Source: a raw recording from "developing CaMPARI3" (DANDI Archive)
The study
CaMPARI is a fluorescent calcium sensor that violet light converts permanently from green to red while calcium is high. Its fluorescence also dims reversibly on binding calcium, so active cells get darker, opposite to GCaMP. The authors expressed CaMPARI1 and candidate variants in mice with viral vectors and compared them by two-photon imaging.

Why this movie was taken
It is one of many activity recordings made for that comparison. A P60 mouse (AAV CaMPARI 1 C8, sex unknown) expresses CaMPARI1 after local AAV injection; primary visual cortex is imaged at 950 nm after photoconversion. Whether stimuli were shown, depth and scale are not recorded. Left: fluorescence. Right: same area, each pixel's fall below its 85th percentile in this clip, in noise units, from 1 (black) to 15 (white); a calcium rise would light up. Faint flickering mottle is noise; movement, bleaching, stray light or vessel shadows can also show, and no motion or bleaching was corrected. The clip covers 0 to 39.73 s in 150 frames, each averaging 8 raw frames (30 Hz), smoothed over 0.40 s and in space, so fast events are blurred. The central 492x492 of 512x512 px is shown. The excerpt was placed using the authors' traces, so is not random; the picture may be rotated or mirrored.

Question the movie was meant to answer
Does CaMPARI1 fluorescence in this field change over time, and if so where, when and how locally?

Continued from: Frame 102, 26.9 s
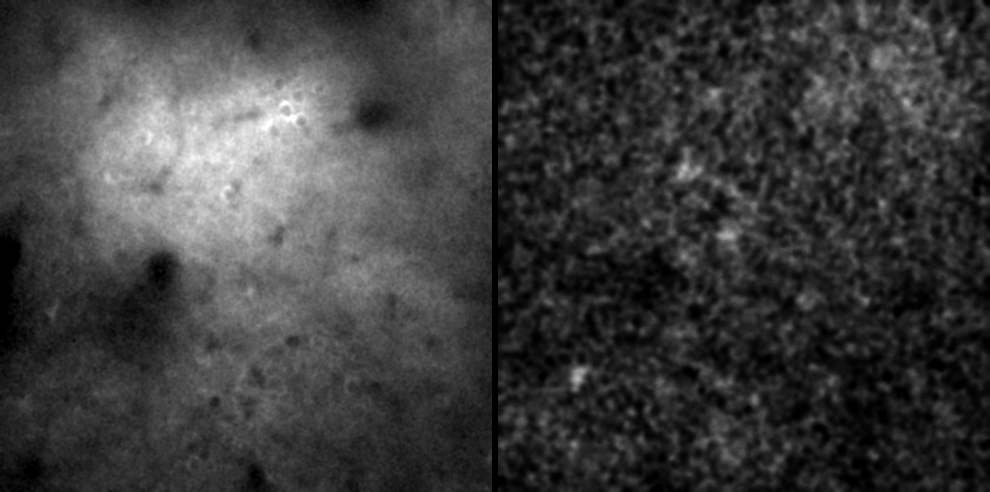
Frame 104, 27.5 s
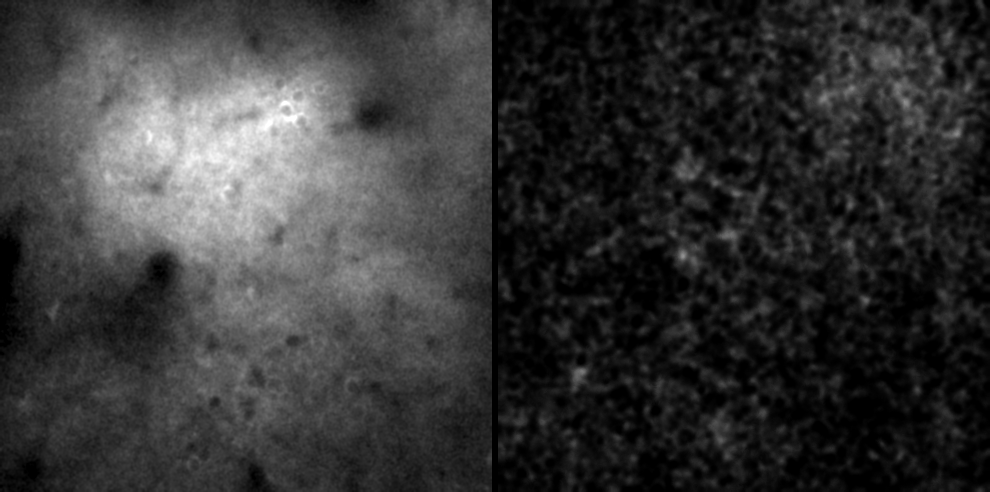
The neuropil is probably returning toward its quiet, bright state, through falling shared calcium or reduced absorption by blood. The sensor brightens across most of the field between 26.9 and 27.5 s, with dimming lingering mainly toward the upper right. The remnant in the brightest patch, the mid-field site and the lower-left site all weaken in place. Relative to adjacent tissue, however, they change by only about one percent and remain 4 to 6% dim, so most of this fading is shared and their calcium is probably still somewhat raised.

One small spot at the patch's lower edge behaves differently: it becomes more compact by 27.2 s and holds to 27.5 s while nearby tissue brightens. A cell or process there may be starting to take up calcium. However, it is weak, has no clear cell outline and lies near a large dark area, probably a vessel, whose edge could shift.

Thin oblique streaks persist as the compact sites fade and may mark edges or processes displaced slightly. Cell outlines elsewhere give no clear sign of a focus change.

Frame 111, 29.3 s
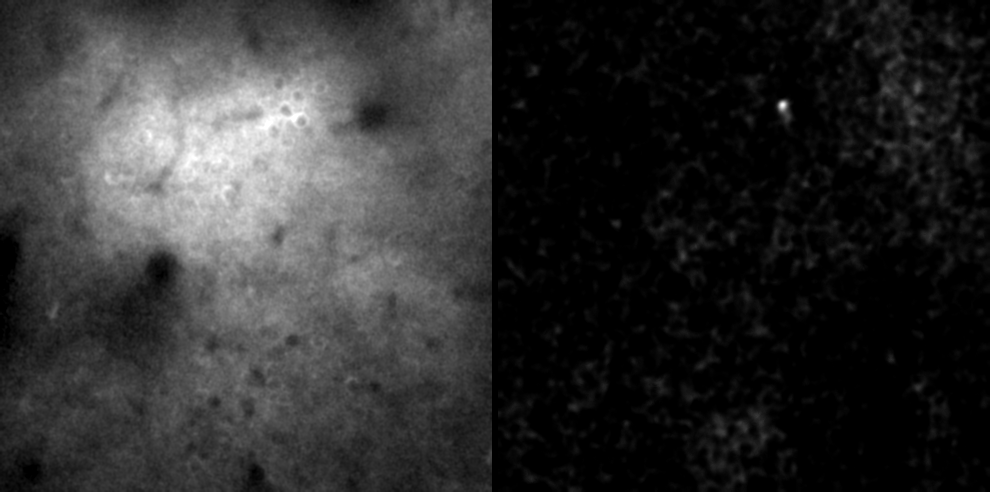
A ring-shaped neuron in the brightest cluster probably takes up calcium again, about 15 s after the same cell dimmed before. The spot is detectable by 28.8 s and strengthens in place to about 8% below adjacent tissue by 29.3 s, while the surrounding tissue brightens, so a shared dimming cannot explain it. Repeated spikes could load calcium this quickly. The loss covers one side of the bright rim and extends over the centre, rather than the whole ring as before. A small local displacement of that rim is therefore harder to exclude, but neighbouring rings and their dark nuclei keep nearly the same brightness, so a focus shift is unlikely.

Elsewhere the neuropil continues toward its bright state, perhaps as activity quiets or blood absorbs less light, with dimming lingering toward the upper right and faintly low in the field. The lower-left site is lost from view by about 28.3 s, and its deficit shrinks to about two percent by 29.3 s. The spot at the patch's lower edge is hardly distinct by 28.8 s and never strengthened, so it is not a convincing calcium event.

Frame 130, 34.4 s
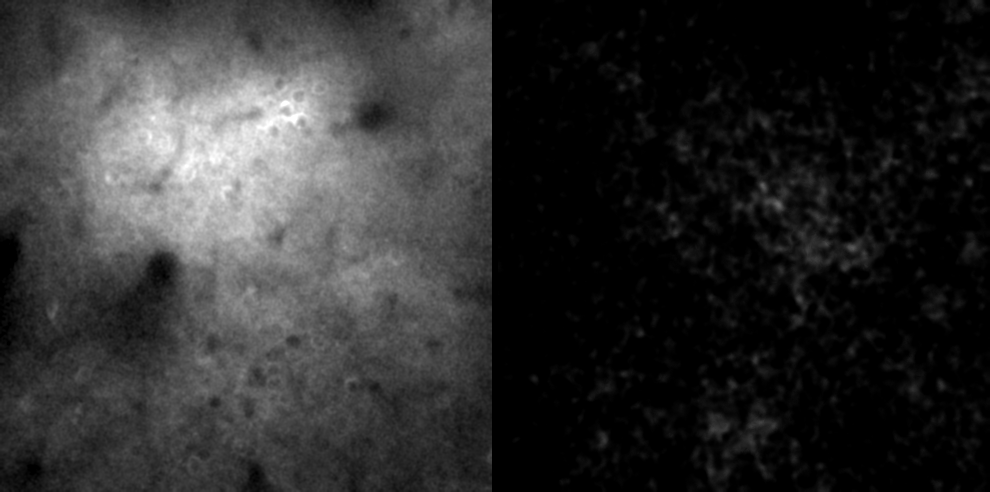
The ring-shaped neuron in the bright cluster probably clears its calcium. Its spot is deepest near 29.6 s and fades in place, losing half of its deficit by 30.7 s and nearly all by 32.8 s. Tissue nearby dims slightly again from about 30.4 to 31.5 s while the spot keeps fading, so shared brightening cannot explain it. A decay over one to two seconds fits calcium removal and its release from the sensor. The bright rim regains its strength without a matching change in neighbouring rings, which favours calcium over focus.

The neuropil approaches its bright state near 30 s, slips back slightly, and reaches it again around 32.8 to 33.6 s, perhaps with little shared activity or little absorption by blood. Dimming then starts at the lower flank of the bright patch by 33.6 s and spreads by 34.4 s, sparing the uppermost tissue. Neuropil activity or vessel dilation could cause this; no single cell stands out.

A faint low-field patch persists throughout, even at 32.8 s. It is broader than a cell and could be local neuropil activity, or a shadow from the dark, probably vascular areas nearby.

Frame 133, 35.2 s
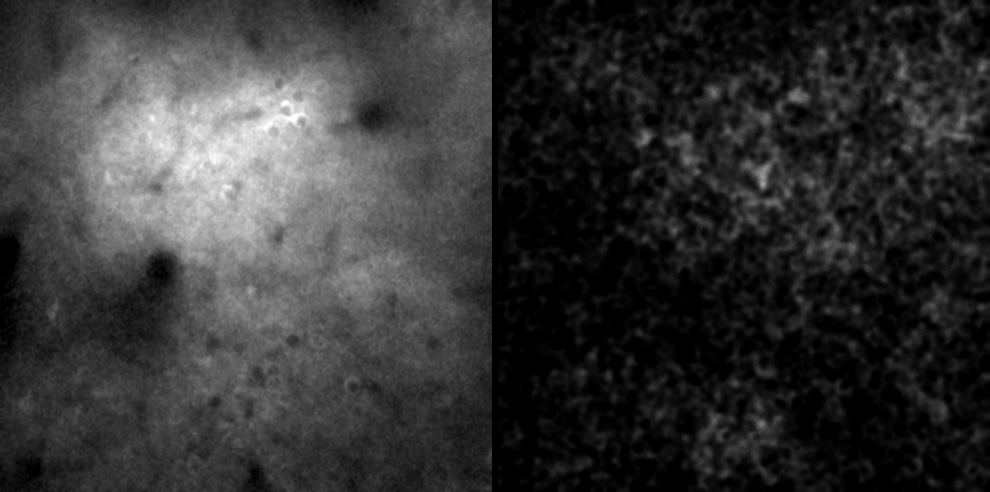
The neuropil dims across nearly the whole field between 34.4 and 35.2 s, perhaps as calcium rises together in many axons and dendrites. The uppermost tissue, spared at 34.4 s, joins by 34.9 s, and the dimming becomes strongest toward the upper right and within the bright patch, while the left edge and much of the middle stay nearer their bright level. Dilating vessels above the tissue could darken it in the same gradual, shared way. Cell outlines do not lose contrast together, so a focus change is less likely.

Two compact sites strengthen clearly above this background, each falling from about 1% to 5% below adjacent tissue. One in the patch grows into a small forked shape by 35.2 s. The other, on the patch's left flank, coincides with a ring-shaped cell with one bright rim. Both may be gaining calcium.

The uppermost site that was dimmed near 24 s is also falling again. A weaker spot beside the bright ring-shaped neurons is visible from 34.9 s. All remain candidates until they recover locally.

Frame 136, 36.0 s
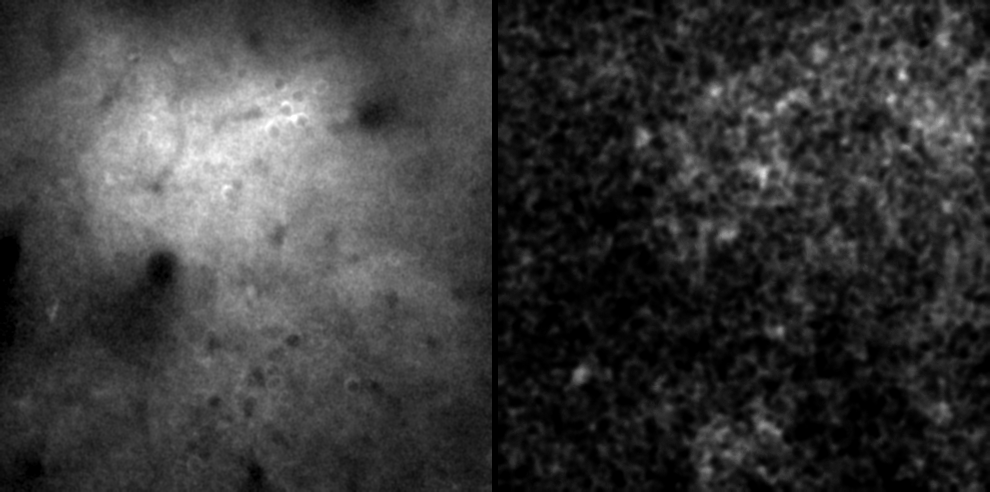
The lower-left and mid-field sites probably take up calcium again, as in each earlier broad dimming, while the neuropil darkens further. The lower-left site is at most faint at 35.5 s, then compact and clear by 35.7 s, and holds its place to 36.0 s, about 7% below its neighbours. It fits a small cell with a bright crescent of cytoplasm, so the same cell is probably firing repeatedly. The mid-field site, at the patch's lower edge, condenses by 36.0 s to about 5% below adjacent tissue.

The forked site in the bright patch dims to nearly 7% below its neighbours without moving, and the cell on the left flank stays about 5% dim. Both could be local calcium rises, but neither has recovered yet. The spot beside the bright ring-shaped neurons stretches into an arc, which fits a shifting edge better than a filling cell body.

Neuropil dims most toward the upper right, and the low-field patch also strengthens. Shared activity could do this, as could vessels above absorbing more light. The tissue barely moves during this onset, so movement does not explain why these sites return.

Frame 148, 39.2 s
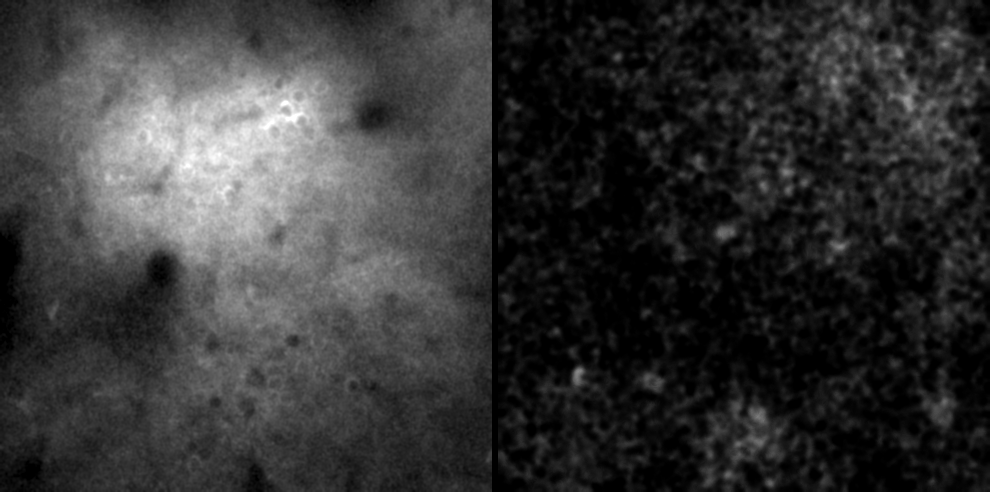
Several sites probably gain and lose calcium on separate schedules while the broad neuropil dimming peaks and then lifts. The forked site in the bright patch loses its shape by about 37.1 s and mostly recovers by 38.1 s, although nearby tissue is still dim, so shared brightening cannot explain its recovery. The mid-field site dims to about 8% below its neighbours near 37.3 s, stays compact and weakens only by 39.2 s. The ring-shaped cell on the patch's left flank is deepest around 36.8 to 37.3 s, then fades. The neuron in the patch that dimmed strongly near 25 s falls again, more weakly, to about 6% near 37.3 s. Repeated firing followed by calcium removal fits these staggered courses.

The lower-left site stays 7 to 8% dim to 39.2 s. Its spot becomes a C shape around a less affected centre, the shape expected when sensor dims in cytoplasm around a nucleus, which supports a cell body. A faint neighbour appears by 39.2 s.

The neuropil recovers from about 37.6 s, last toward the upper right; the low-field patch persists. Neuropil activity or overlying blood could drive this shared cycle.

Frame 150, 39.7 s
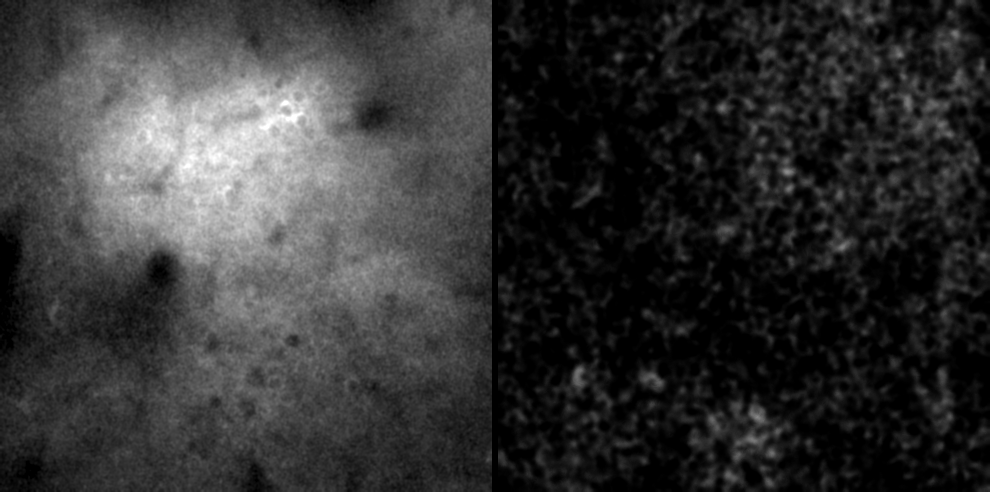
The neuropil continues its return toward the bright state, with dimming easing further toward the upper right, as shared calcium falls or overlying blood absorbs less light. The mid-field site is barely distinct by 39.7 s. It recovers more than the tissue beside it, consistent with a cell or process finishing its calcium clearance. The lower-left C-shaped site weakens slightly, while its fainter, arc-shaped neighbour and the broad low-field patch hold. A thin oblique streak on the patch's left flank is uncertain, because the last images average fewer raw frames and are noisier.

Over the whole clip, CaMPARI1 fluorescence does change reversibly: broadly over several seconds, and in compact sites over about one to six seconds. The neuron in the bright patch near 25 s and the ring-shaped neuron near 13.6 s are the strongest calcium candidates, because each dims as a cell body and recovers while its neighbours behave differently. The mid-field and lower-left sites return with every broad episode. The tissue stays within a few percent of a cell width, and outlines show no consistent defocus, so movement is a weak explanation; the broad changes remain ambiguous between calcium and blood.

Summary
CaMPARI1 fills neurons and the surrounding neuropil. Calcium entering during firing should dim it, and calcium removal should restore it. Most ring-shaped cells probably have sensor in the cytoplasm around a darker nucleus.

Broad dimming of about 6% is deepest near 1, 12, 26 and 37 s and lifts between, most completely near 7, 19 to 20 and 33.6 s. Shared neuropil activity could cause this. So could vessels above absorbing light, which also dims calcium-insensitive GFP in mouse visual cortex (PMC12119086). The tissue moves by less than a twentieth of a cell width, and outlines show no consistent defocus.

Compact sites dim further, by about 6 to 12% relative to adjacent tissue. A mid-field site and a lower-left site return in all four episodes. A spot beside the mid-field site dims at 8.3 s. A neuron in the brightest patch dims most strongly near 25 s and again weakly near 37 s. A ring-shaped neuron in the bright cluster dims near 13.6 and 29.6 s, recovering by half within about a second each time.

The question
Largely answered for where, when and how locally; only partly for cause. CaMPARI1 fluorescence changes reversibly at two scales: broadly over several seconds, most often strongest toward the upper right, and in compact sites of roughly cell-body size for about one to six seconds. The 0.0 s frame shows the mid-field site, 22.7 s the compact candidates in the patch within broad dimming, and 39.7 s the lingering low-field and lower-left dimming. The events at 13.6 s and 24.8 to 26.9 s best support calcium: each fills a cell outline, while neighbouring tissue behaves differently. At 29.3 s the same ring-shaped neuron dims over part of its body while surrounding tissue brightens, a somewhat weaker case. Sites in the lower left and on the patch's left flank also match cells, but the mid-field, forked and smaller sites have unclear outlines. No calcium-insensitive signal was recorded, so the broad component cannot be assigned.

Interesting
1. Broad dimming recurs roughly every 11 to 14 s, with a similar pattern each time. A second recording from the same animal shows about the same amplitude and similar spacing. The rhythm, near 0.08 Hz, lies in the vasomotion range of awake mouse cortex, 0.05 to 0.25 Hz (PMC12361817), but slow brain-state changes could share it. Two dark, probably vascular areas in the field show no clear matching change in size, so surface vessels would have to act. Recurrence is clear, cause uncertain. Recording vessel diameter, pupil size and a calcium-insensitive fluorophore together would separate these.

2. The mid-field and lower-left sites dim beyond their neighbours in step with every broad episode, far more closely than places chosen at random. They could be neurons locked to a shared network state, or places where absorption is locally stronger. The lower-left site becomes C-shaped like cytoplasm around a nucleus, favouring a neuron. Confidence is moderate for the recurrence, lower for its cause. The same calcium-insensitive control would test it.

3. Other cells follow their own schedules. The ring-shaped neuron dims twice as surrounding tissue brightens, and two adjoining lobes in the bright patch diverge near 25 s. Independent firing is the simplest explanation. Confidence is fairly high that they are local, lower on the identity of the second lobe. Sparse labelling with a structural marker and fast volumetric imaging would identify them.

